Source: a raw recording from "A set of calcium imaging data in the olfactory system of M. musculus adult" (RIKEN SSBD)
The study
The collection holds in vivo two-photon GCaMP recordings from adult mice, covering sensory neuron cell bodies, their axon terminals in olfactory bulb glomeruli, and mitral/tufted cells. It compares activity during nasal airflow and during odors at several dilutions.

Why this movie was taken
It is trial 1 at airflow rate 300 (probably mL/min) in field posterior2, one of several repeats and rates in the same field. GCaMP (variant not recorded) is in olfactory sensory neuron axon terminals. Both panels show the same 509 x 509 µm field, 1.99 µm per pixel. Left: fluorescence in gray, lightly smoothed. Right: dF/F against the mean of 0-9 s, blurred by 4 µm; black no change, red +12%, yellow +32%, white +60% or more, blue -10%, cyan -20%. There are 104 frames, 0.429 s apart (3-frame running mean), 0.0 to 44.2 s of a 45 s recording. Stimulus times are not recorded; onset at about 13 s is only inferred from sampled trials of the series. Motion, bleaching and detector offset are not corrected. Single sniffs cannot be resolved, and fast flicker or banding may be aliasing.

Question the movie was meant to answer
Does fluorescence in the sensory axon terminals change during nasal airflow, and if so where, when and in which direction?

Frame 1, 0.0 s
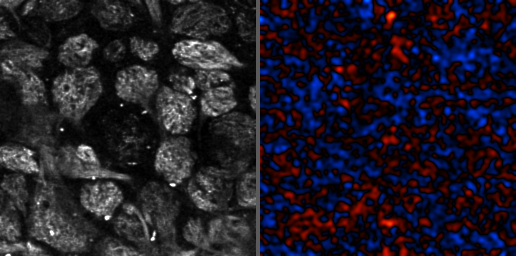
Olfactory sensory axons enter the bulb here and sort into glomeruli, the rounded, mottled territories up to roughly 100 µm across, each separated from its neighbours by dark gaps where unlabelled juxtaglomerular cells and vessels probably lie. From other work, each glomerulus gathers axons from neurons sharing one odorant receptor, and these release glutamate onto mitral, tufted and periglomerular dendrites. The fibrous streaks running into or between some glomeruli are probably axon bundles, and the dark pits within them are probably unlabelled dendrites or other processes.

Spikes open presynaptic calcium channels, so GCaMP reports the calcium that drives release. Many sensory neurons also respond to air pressure, apparently through the same cAMP cascade that odorants use, so airflow alone may excite some glomeruli. A fall could mean reduced ongoing firing or presynaptic inhibition by GABA-B and D2 receptors.

At present the terminals sit at baseline. Resting brightness differs widely between glomeruli, and one central glomerulus is very dim, but this may reflect expression, axon density or depth as much as calcium. The dF/F signal is a fine patchwork of small rises and falls that outlines no glomerulus, as expected from noise inside the reference period. A faint regional excess at lower left could be slight motion or drift.

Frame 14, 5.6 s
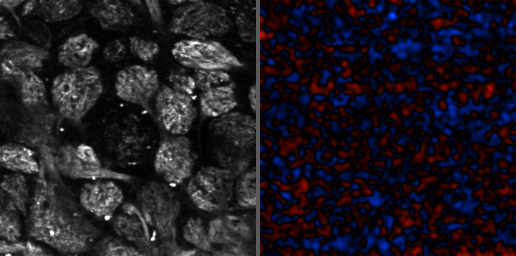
The sensory terminals remain near resting calcium, with no sustained input recruiting a group of glomeruli. Anatomy and resting brightness barely change, and most of the dF/F patchwork reshuffles between frames; bands crossing both glomeruli and gaps are better explained by line noise, motion or aliasing than by release sites.

Two neighbours may show weak, unsynchronised fluctuations. The small glomerulus facing the blunt end of the bright spindle-shaped one, last in a row of three, sits about 3% above its mean until about 4.3 s, then about 3% below it from 5.1 s. The spindle starts about 4% below, rises weakly by 1.7 s and is back near its mean at 5.6 s. Spontaneous firing or breathing-driven input shared by same-receptor axons could do this, but averages of 3-4% could as easily be small focus shifts.

The earlier lower-left excess does not persist, so it was not a response.

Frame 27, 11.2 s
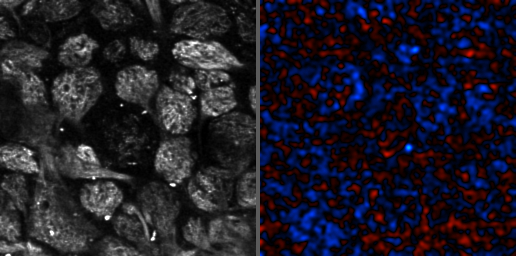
The sensory terminals still receive no broad, shared excitation, but two glomeruli drift below their reference calcium level before the inferred airflow onset. The small glomerulus at the blunt end of the spindle continues its earlier decline, averaging about 7% below reference at 9.4 s, about 12% in its deepest parts, and easing to about 4% by 11.2 s. The large lower-left glomerulus is also reduced by about 3% from 8.6 s onward. Because these dips last several frames and stay mostly within single glomeruli, they could reflect less spontaneous firing among same-receptor axons, or presynaptic inhibition. They are small, however, and repeats of this field show no such early dip at the spindle's end, so drift or a slight focus change is at least as likely.

Other changes are less convincing. The large pitted glomerulus brightens in one patch at 8.6-9.4 s, then shows a reduced rim at 11.2 s, which suggests tissue movement more than firing. The dim central glomerulus dips by only about 2% near 6.4-7.3 s, and its low baseline exaggerates noise in dF/F.

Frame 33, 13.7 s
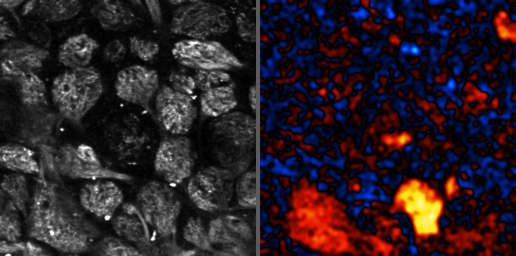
A subset of sensory axons is now strongly excited, and calcium is rising in their terminals, close to the inferred airflow onset. The large, dim glomerulus on the outer side of the curved axon bundle starts weakly at 13.3 s and averages about 30% above baseline at 13.7 s, up to about 40% in places, visibly brightening in raw fluorescence too. The large lower-left glomerulus, still about 4% low at 12.9 s, reverses to about +10%. Rises of similar size appear in a glomerulus at the upper-right edge and one at the lower border, with a smaller one in part of the dim central glomerulus, where low baseline inflates dF/F.

The two main signals fill whole glomeruli while the round one between them stays near baseline, which argues against focus shift. It fits same-receptor axons firing together, probably through airflow-driven pressure or odor traces opening cAMP-gated channels and then presynaptic calcium channels. In other work, airflow excites sensory axons in about half of all glomeruli, with strengths that vary between them [PMC13116878]. The apparent stagger is about one frame, so frame averaging prevents ranking these first latencies.

The small glomerulus at the blunt end of the spindle keeps a local dip that began earlier, so airflow need not have caused it.

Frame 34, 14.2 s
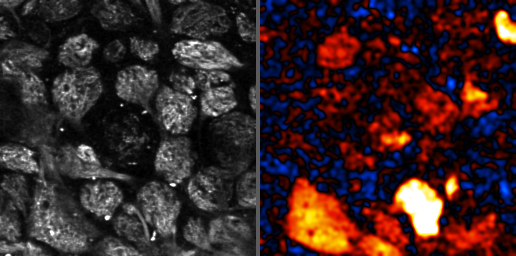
Excitation is deepening in the first responders and reaching further receptor-defined axon groups. Calcium in the terminals on the outer side of the curved bundle passes the +60% display limit over much of the glomerulus; raw fluorescence, which is not clipped, puts its average near +65%. The large lower-left glomerulus climbs to about +22%, the lower-border one to about the same, and the upper-right edge one to about +35%, beyond the limit in its core.

The largest member of the row of three, above the large pitted glomerulus, now rises by about 9% across its whole outline. Two neighbours below the spindle join in: the one directly below reaches about +14%, and the one diagonally below about +7%. In the first, a wedge of terminals rises about twice as much as the rest, so one apparent glomerulus may hold two axon groups. These later signals probably reflect weaker or slower drive to other receptor types, but a smaller signal also takes longer to clear the noise, and GCaMP itself rises slowly.

The round glomerulus between the two strong responders stays near baseline while anatomy holds still, so input remains selective and focus shift is unlikely. The early dip at the spindle's blunt end shrinks to two small spots, giving no sign of airflow-driven suppression there.

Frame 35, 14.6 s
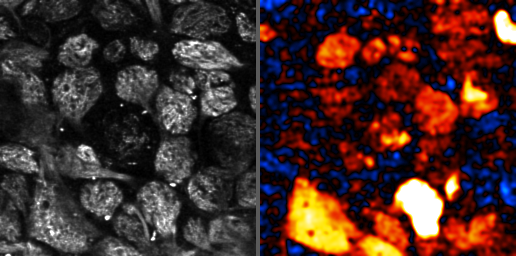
Airflow-period excitation is spreading to more receptor-defined axon groups. The two smaller members of the row of three, next to the spindle, newly gain calcium, about 10% on average but unevenly. One is the glomerulus that had dipped before airflow; two low spots persist inside it while the terminals around them rise, so its dip did not predict suppression. The row's largest member reaches about 15%, the glomerulus diagonally below the spindle about 13% and the one directly below about 24%, while the round one beneath the row shows a fainter rise. This graded recruitment probably reflects different receptor sensitivities to pressure or odor traces, although slow GCaMP and frame averaging blur the exact order.

The large lower-left glomerulus climbs to about 30% and the strongest responder to about 100% in unclipped raw fluorescence, so both groups are probably still firing. The round glomerulus between them remains near baseline. The dim glomerulus inside the bend of the curved bundle rises only about 17%, so closeness to the bundle does not predict response strength. A separate small dip marks the glomerulus tucked beneath the spindle.

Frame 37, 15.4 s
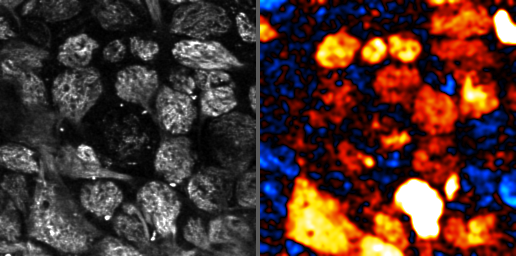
The sensory input is diverging in time: some axon groups level off while others are still accumulating calcium. The row of three climbs to about 25-35% and fills out across each outline. The large lower-left glomerulus peaked at about 15.0 s and holds just above 30%, so calcium entry there nearly balances clearance. The strongest responder, though past the display limit, can be followed in raw fluorescence: at about +125% its rise is slowing.

Weaker recruitment also widens: the spindle, the large glomerulus above it and the round one below the row reach about 10-15%. Slower receptor-driven excitation or continued firing summed by GCaMP could explain the late climb.

Falls also become clearer, with the right-edge glomerulus, slightly low since 14.2 s, deepening to about 12% below baseline and the left-edge one to about 6%. A small fall also begins in the glomerulus tucked beneath the spindle, a different one from the row member that dipped before airflow and is now excited. GABA or dopamine released by juxtaglomerular cells could reduce terminal calcium, as could less ongoing firing; their start just after excitation links them to this phase, though at the field edges drift remains possible.

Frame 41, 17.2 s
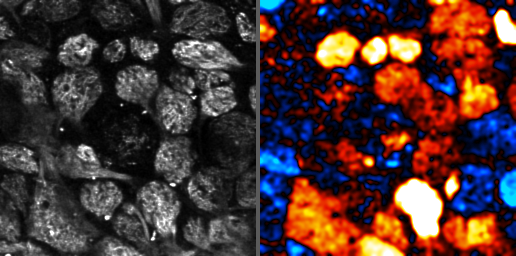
The sensory input now splits into adapting, accumulating and suppressed groups. The large lower-left glomerulus is well past its peak, down from above 30% to about 20% across its outline, so calcium clearance there exceeds entry. The strongest responder has also turned: raw fluorescence peaks near +130% at 15.9 s and is now nearer +117%. Because the row of three still climbs, to about 40-50%, simple loss of airflow is an unlikely cause. Calcium-calmodulin desensitization of the cAMP cascade, or presynaptic inhibition, could explain the early decline. The glomerulus diagonally below the spindle halves to about 7%, while the round one below the row strengthens slightly.

Suppression becomes more glomerular: the right-edge glomerulus reaches almost 20% below baseline, the left-edge one about 12%, and the large dim right-hand one about 6%. The round glomerulus beside the right-edge one is only about 4% low over most of its outline, and the small one tucked beneath the spindle has fallen by a similar amount. Steady anatomy, unchanged dark gaps and neighbouring rises argue against bleaching or global motion. Lateral GABA or dopamine release, or reduced ongoing axon firing, would both fit; terminal calcium alone cannot separate them.

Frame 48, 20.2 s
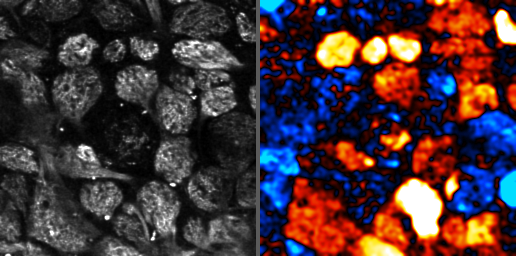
The axon groups keep adapting at different rates, while the low-calcium groups hold or deepen. The large lower-left glomerulus slides gradually from about 20% to 12%, and the one diagonally below the spindle, weak already, returns to baseline. The strongest responder is still beyond the display limit, but raw fluorescence shows it adapting too, from about +117% to +94%. The row of three stops climbing and holds near 40-50%, so calcium entry there now roughly balances clearance. Because that plateau persists, airflow has probably not ended; receptor-specific desensitization, or presynaptic inhibition of selected terminals, remains the better explanation.

The left-edge glomerulus falls to about 14% below baseline, and the small one tucked beneath the spindle is now about 9% low across its outline. The right-edge one passes the lower display limit, to about -27% in raw fluorescence. These confined falls fit less spontaneous firing or GABA/dopamine inhibition. A weaker fall of about 7% also spreads through the hazy tissue above the left-edge glomerulus, without a clear glomerular outline. Out-of-focus axons or light absorption by blood could explain that part, so not every fall should be read as suppression.

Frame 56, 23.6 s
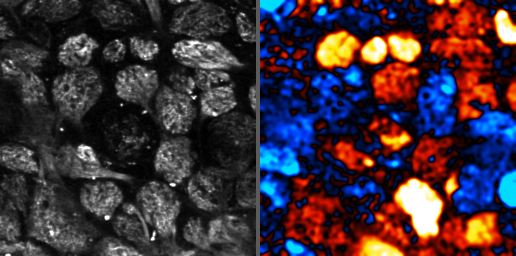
Most excited axon groups lose calcium, including the strongest, while the row of three is best sustained. The large lower-left glomerulus drops from about 12% to a patchy 5%, the one directly below the spindle to about 9%, and the one inside the bend of the curved bundle to about 10%. The strongest responder continues its steady adaptation to about +74%, still past the display limit. In the row, the largest member slips to about 33% while the smaller pair stays near 45-50%, so drive to those receptor types has probably not stopped.

The glomerulus diagonally below the spindle, weakly excited earlier, now lies about 7% below baseline across its outline, and the large pitted one about 5%. Both slid down over about 3 s, from 19.3 to 22.3 s, and stayed low. Reduced ongoing firing after adaptation, or GABA/dopamine inhibition of the terminals, could explain this. Repeats at this airflow rate keep the diagonal glomerulus above baseline throughout, so its reversal may partly reflect drift in this trial, where it was already about 5% low before onset. Unlabelled gaps fall by no more than about 2%, so any loss shared across the field is small.

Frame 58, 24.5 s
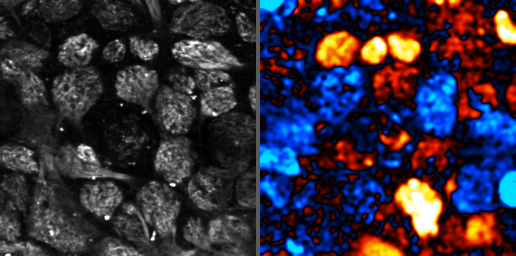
The sensory terminals begin to lose calcium almost together, suggesting that airflow drive is ending or weakening, about 10 s after its inferred onset. The strongest responder had been sinking slowly, but from 23.6 to 24.5 s its fall steepens about fourfold, from about +74% to +51%, and only this brings it below the display limit. The row of three leaves its plateau, reaching about 25% in its largest member and 40% in the smaller pair, while the upper-right and lower-border responders also weaken. The large lower-left glomerulus, and the one directly below the spindle, reach baseline. With less calcium entry, pumps and exchangers would lower terminal calcium, though slow GCaMP decay would make the fall look gradual.

Not all of this is necessarily reduced drive. The round glomerulus between the two main responders, previously near baseline, becomes about 5% negative, and the diagonal and large pitted ones deepen to about -12% and -8%. A small shared focus change could contribute, although the raw anatomy holds steady and dark gaps do not darken further. The strongly reduced edge glomeruli do not recover, so there is no sign yet of release from suppression.

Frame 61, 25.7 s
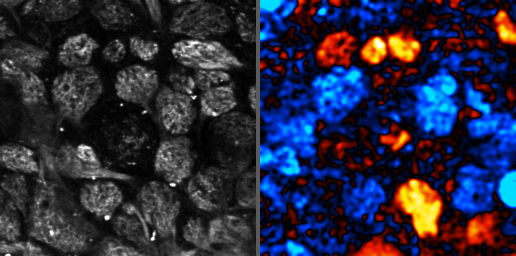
The sensory terminals keep losing calcium, but at different rates, which strengthens the case that airflow drive has weakened or ended. The strongest responder falls from about 50% to 30%. In the row of three, the largest member drops from about 25% to 9%, while its two neighbours lose only about a third and stay near 27-30%. Calcium clearance at a similar rate everywhere would shrink them proportionally, so the slower pair probably still receives some input, through lingering receptor activation or odor, though indicator level and local buffering could also differ.

Several glomeruli that had been excited undershoot: the one directly below the spindle reaches about -8%, and the spindle and lower-left one about -3%. The diagonal glomerulus deepens to about -14%, and the large pitted one to about -12%. Repeats at this rate show a similar brief trough in several of these glomeruli, which fits less ongoing firing after excitation, or lasting GABA/dopamine inhibition, better than random focus drift. The left-edge glomerulus becomes slightly less negative, arguing against a uniform focus or hemodynamic loss; raw fluorescence shows the right-edge one, past the lower display limit, only just beginning to ease.

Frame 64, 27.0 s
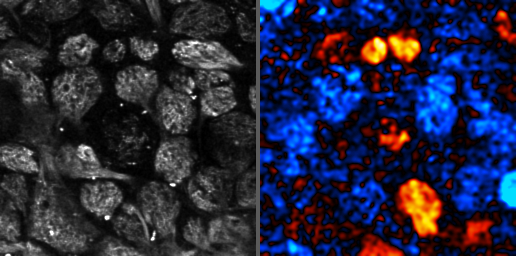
The sensory terminals are now returning toward resting calcium from both directions, as expected if airflow drive has ended and both excitation and suppression are fading. The strongest responder slides from about 30% to 20% and the largest member of the row of three to about 5%, while its two neighbours hardly move, at about 26-28%. Pumps and exchangers are probably clearing calcium, with slow GCaMP unbinding prolonging the fall.

Meanwhile the left-edge glomerulus recovers from about -12% to -5%, the large pitted one from -12% to -8%, and the diagonal one from -14% to -12%. The right-edge glomerulus stays at the lower display limit, but raw fluorescence shows it rising there too, from about -26% to -22%. This is the first broad relief from suppression, and it fits waning GABA/dopamine inhibition or resuming spontaneous firing; bleaching would not reverse. The hazy tissue above the left-edge glomerulus lightens by only about 2% and the lower-left one returns to baseline, so a small shared focus or hemodynamic recovery may contribute.

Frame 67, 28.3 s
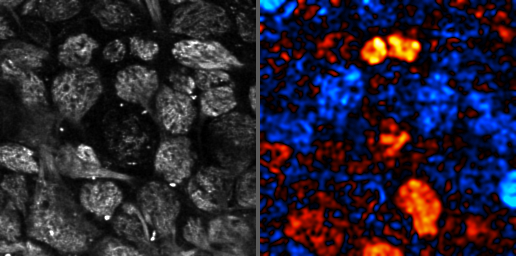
Resting input now seems to be returning in some sensory axon groups, and a few climb above baseline while most airflow-excited terminals fade or hold. The left-edge glomerulus, suppressed during airflow, passes from slightly negative to about +4% between 27.5 and 28.3 s. The large lower-left one, which had adapted to baseline, rises again to a similar level, and the lower-border responder recovers from about 11% to 18%. Repeats of this trial also show the left-edge recovery and the lower-left rise at this time, so these are probably off-responses: relief from GABA/dopamine inhibition, recovery from desensitization or renewed breathing-driven firing. The hazy tissue above the left-edge glomerulus stays about 5% low, so a uniform brightness recovery is unlikely, but a negative rim persists on the round glomerulus between the main responders, and local tissue shift could contribute.

Elsewhere, the strongest responder eases to about 15%, and the upper-right responder nears baseline. The smaller pair in the row of three barely declines from about 25%, consistent with lingering drive. The diagonal glomerulus keeps recovering, to about -7%, the right-edge one is still near -17%, and the large pitted one hardly changes, so suppression lifts at different rates.

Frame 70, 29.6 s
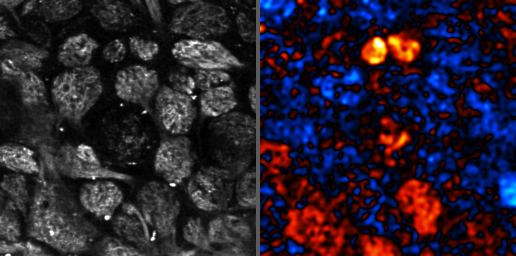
The sensory terminals continue returning toward rest from both directions, while the small rebound in the large lower-left glomerulus persists. The strongest responder declines steadily from about 15% to 10%, and the lower-border one from its brief rise of 18% to 14%, consistent with calcium clearance after airflow drive ends. The pair in the row of three parts slightly: the smaller member holds near 27%, while its neighbour slips from about 25% to 18%. Both still exceed the strongest responder; lingering receptor activation or retained odor could keep those axons firing, though slow local clearance remains possible.

Suppression keeps lifting: the diagonal glomerulus nearly reaches baseline, the large pitted one breaks into residual negative patches, and the right-edge one rises to about -13%. Waning GABA/dopamine inhibition or returning spontaneous firing would fit.

The lower-left glomerulus holds near 6%, even as the negative rim on its round neighbour fades, making tissue shift a less likely cause of this rebound. The dim central glomerulus keeps a branched excess, perhaps from a few active axon fascicles, but its low baseline magnifies small displacements too.

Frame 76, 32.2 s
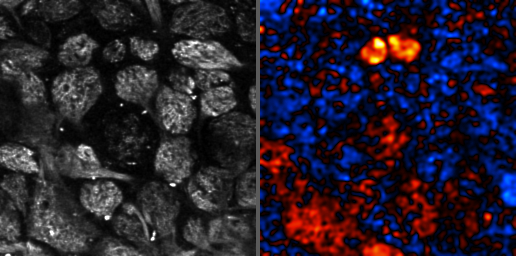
The sensory terminals settle further toward rest, but recovery is uneven between receptor-defined groups. The strongest responder falls from about 10% to a patchy 4%, slightly more than halving in 2.6 s, as over the previous interval. In other neurons most GCaMP variants decay faster than this, so dwindling axon firing or slow terminal calcium clearance probably sets the pace. In the row of three, the smallest member now drops from about 27% to 19% and rejoins its neighbour, which holds at 18%; both still fit lingering receptor activation or retained odor.

The large pitted glomerulus loses its residual negative patches by about 31.7 s, so its suppression has essentially lifted. The right-edge one climbs only to about -10%, which could mean persistent inhibition or reduced firing, but also edge drift or bleaching.

The lower-left and left-edge rebounds both hold near 6%, and the lower-border responder near 13%. The branched central excess weakens and changes shape, which favours noise or displacement over a fixed set of active axons.

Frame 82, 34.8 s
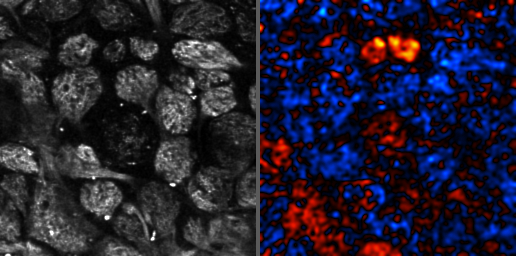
The last of the airflow response is clearing, and some axon groups now dip slightly below reference. The strongest responder is essentially back at baseline. The pair in the row of three separates again: the smaller, dimmer member continues a steady fall that began near 31 s, down to about 10%, while its neighbour stays near 16%. Lingering receptor activation or retained odor is therefore probably outlasting in one receptor type.

The right-edge glomerulus keeps rising, from about -10% to -6%, so irreversible bleaching cannot explain its long fall; waning inhibition or returning spontaneous firing could.

The glomerulus with the tapering axon bundle becomes about 5% negative across most of its outline by 34.3 s. The spindle also stays weakly negative, near -6%. Late presynaptic inhibition or less firing is possible, but the changes are small, and the round glomerulus below the bundle now has opposing edge signals, suggesting slight tissue or focus shift. Meanwhile the lower-left rebound contracts to about 4% and turns patchier.

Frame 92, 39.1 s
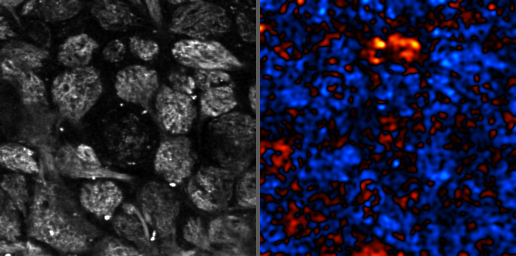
Most sensory terminals are now near resting calcium, but one weak late input persists. The larger member of the pair in the row of three still holds about 11-13%, roughly 15 s after airflow apparently ended. Repeats at this rate show a similar long tail in the same glomerulus, so it is probably a property of this axon group: lingering receptor activation or retained odor could sustain it, as could slow clearance.

The smaller member fades unevenly to about 7%, with a stronger excess remaining on the side toward its neighbour. Axons sharing one receptor should decline more evenly, so slight displacement may contribute.

The spindle deepens to about -10% at 36.0-36.5 s, then recovers to about -6%. Its confined outline fits a brief drop in axon firing or presynaptic inhibition, though its bright fibers are sensitive to focus shift.

The lower-left rebound, only about 4%, lasts until 38.2 s, then vanishes by 39.1 s as weak falls spread across glomeruli and gaps. A shared focus or hemodynamic change may therefore contribute. Small left-edge and lower-border excesses persist, so the loss is not uniform.

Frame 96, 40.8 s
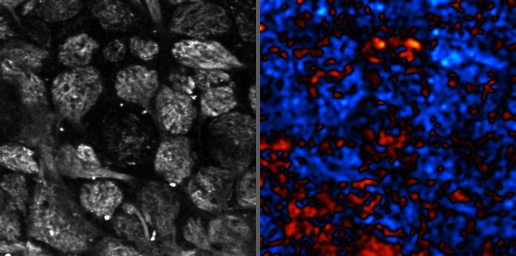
The last airflow-recruited terminals now lose more calcium, as the excess in the larger member of the pair falls from about 11% to 6% between 39.1 and 40.8 s, leaving patchy remnants, and the smaller member fades to about 4%. Dwindling receptor activation or retained odor, followed by calcium clearance, would fit, although the uneven remnants could include slight displacement.

The spindle falls again, to about -9%, most unevenly toward its blunt end. Less axon firing or renewed presynaptic inhibition could do this, but such a change in a bright, fibrous glomerulus could also be focus shift, as could the opposing signals within the large pitted one. Gaps between glomeruli are also about 3% low, which supports a small shared change.

The lower-left glomerulus regains only a patchy 1-2% from 40.3 s, too little to show renewed firing. The dim central excess also remains patchy, and its low baseline exaggerates it.

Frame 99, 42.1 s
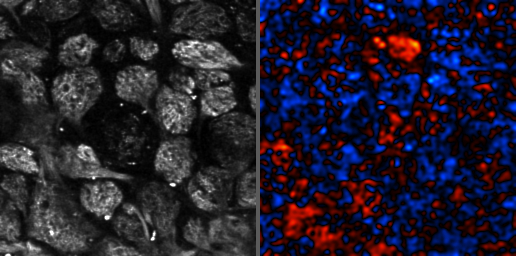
The larger member of the pair in the row of three regains a little terminal calcium signal, its excess refilling from about 6% at 40.8 s to 11% at 42.1 s across most of its outline. Renewed firing, perhaps breathing-driven, on top of lingering receptor activation or retained odor could do this. However, the neighbouring spindle recovers over the same frames from about -9% to -3%, and weak falls ease across many glomeruli and gaps. A shared focus or hemodynamic change probably explains much of both the earlier dip and this return.

The smaller member does not refill, so the recovery is not uniform. The lower-left glomerulus stays only about 3% above reference and the lower-border responder near 6-7%, close to the size of baseline fluctuations. The dim central excess again changes shape, which suggests noise or displacement more than stable axon activity.

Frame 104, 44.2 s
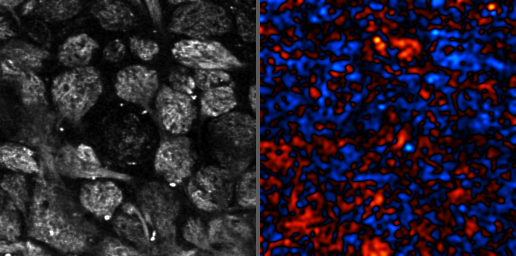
The sensory terminals end the recording near resting calcium, with only weak local fluctuations. The larger member of the pair in the row of three eases slightly, from about 10% to 8-9%, breaking from a nearly complete outline at 42.5 s into a curved remnant, while the spindle slips from about -4% to -6%. These last steps are within the noise of both glomeruli, so they cannot separate firing from a small shared focus shift.

The round glomerulus between the main responders gains a ring-like excess at 42.9-43.3 s, about 4% on average and 10% in places, which then shrinks to one side. Breathing-driven firing is possible, but a negative streak along the nearby tapering bundle and opposing spots at the dim central glomerulus suggest displacement. The lower-border responder rises again from about 6% to 10%, so its terminals have not settled fully.

Overall, airflow probably evoked selective excitation, varied adaptation and reversible falls; these last changes are too small and ambiguous to add a response.

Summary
Axons from sensory neurons sharing an odorant receptor converge in each glomerulus. Their spikes open presynaptic calcium channels, so GCaMP reports the calcium that drives glutamate release. Until about 13 s the terminals stayed near rest, with only weak local fluctuations. At 13.3-14.6 s a subset was excited: the dim glomerulus on the outer side of the curved bundle rose past the display limit to about +130% at 15.9 s in unclipped fluorescence, the large lower-left one peaked just above 30% at 15.0 s, and others rose less or later.

The groups then diverged. The lower-left glomerulus adapted to baseline by 24.5 s and the strongest declined steadily to about 74% by 23.6 s, while the row of three climbed more slowly, to about 40-50%, and mostly held. Several other glomeruli fell, by about 10-15% and by nearly 30% at the right edge, probably through less ongoing firing or presynaptic GABA/dopamine inhibition. From about 24 s excited terminals lost calcium together and faster, suggesting that airflow drive ended. Falls reversed over the next 10 s, the lower-left glomerulus rebounded slightly, and the smaller pair of the row stayed elevated longest. By 44.2 s most terminals were near rest.

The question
Largely answered. Terminal fluorescence clearly changes, selectively and in both directions. Rises filling whole glomeruli appear at 13.3-14.6 s, most strongly beside the curved bundle and in the upper-right-edge, lower-border and lower-left glomeruli, while the round glomerulus between the two main responders stays near baseline. The row of three follows, reaching half its peak about 1 s after the first responders. Falls begin at about 14-17 s at the right and left edges and beneath the spindle, last until about 25 s, then reverse.

The main rises, and the edge and beneath-spindle falls, recur at the same times in three repeats and at lower airflow rates, while unlabelled gaps stay nearly flat, so both directions are secure. Stimulus times are not recorded, and these movies cannot separate pressure from odor traces. The fall of the glomerulus diagonally below the spindle to -14% does not recur at this rate, and events after about 36 s are small enough to be focus or hemodynamic shifts.

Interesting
1. Adaptation differs between receptor groups: the lower-left glomerulus decays while the row of three still climbs. In sampled trials at rates 50 and 100 the row's largest member also decays within seconds, so its plateau appears to depend on airflow rate. Receptor-specific desensitization or sustained pressure sensitivity could explain this; high confidence in the divergence, less in the cause. Test: graded rates and durations, with odor-free air and with GABA-B/D2 antagonists.

2. Some glomeruli fall during airflow and recover afterwards; the left-edge one drops about 15%, then rises to about 5% above rest. Its rebound is near 30% at the lower rates sampled. Resting glomerular activity partly driven by airflow leaves room for decreases [PMC13116878]. GABA-B inhibition is thought to act mostly within a glomerulus [PMC7335155], so reduced axon firing is a strong alternative to lateral inhibition, although dopamine/GABA short axon cells do link glomeruli [PMC7304284]. High confidence in the fall, low in its cause. Test: soma recordings of the same receptor type, and the same antagonists.

3. The row of three share a plateau but not an offset: the largest member fades to about 5% by 27 s, while the pair stays near 27%, and near 18% at 32.2 s. Repeats at this rate show the same slow tail. This suggests lingering receptor activation or retained odor; moderate confidence, since clearance or indicator level may differ. Test: filtered air, varied rates, and decay after brief optogenetic axon stimulation.

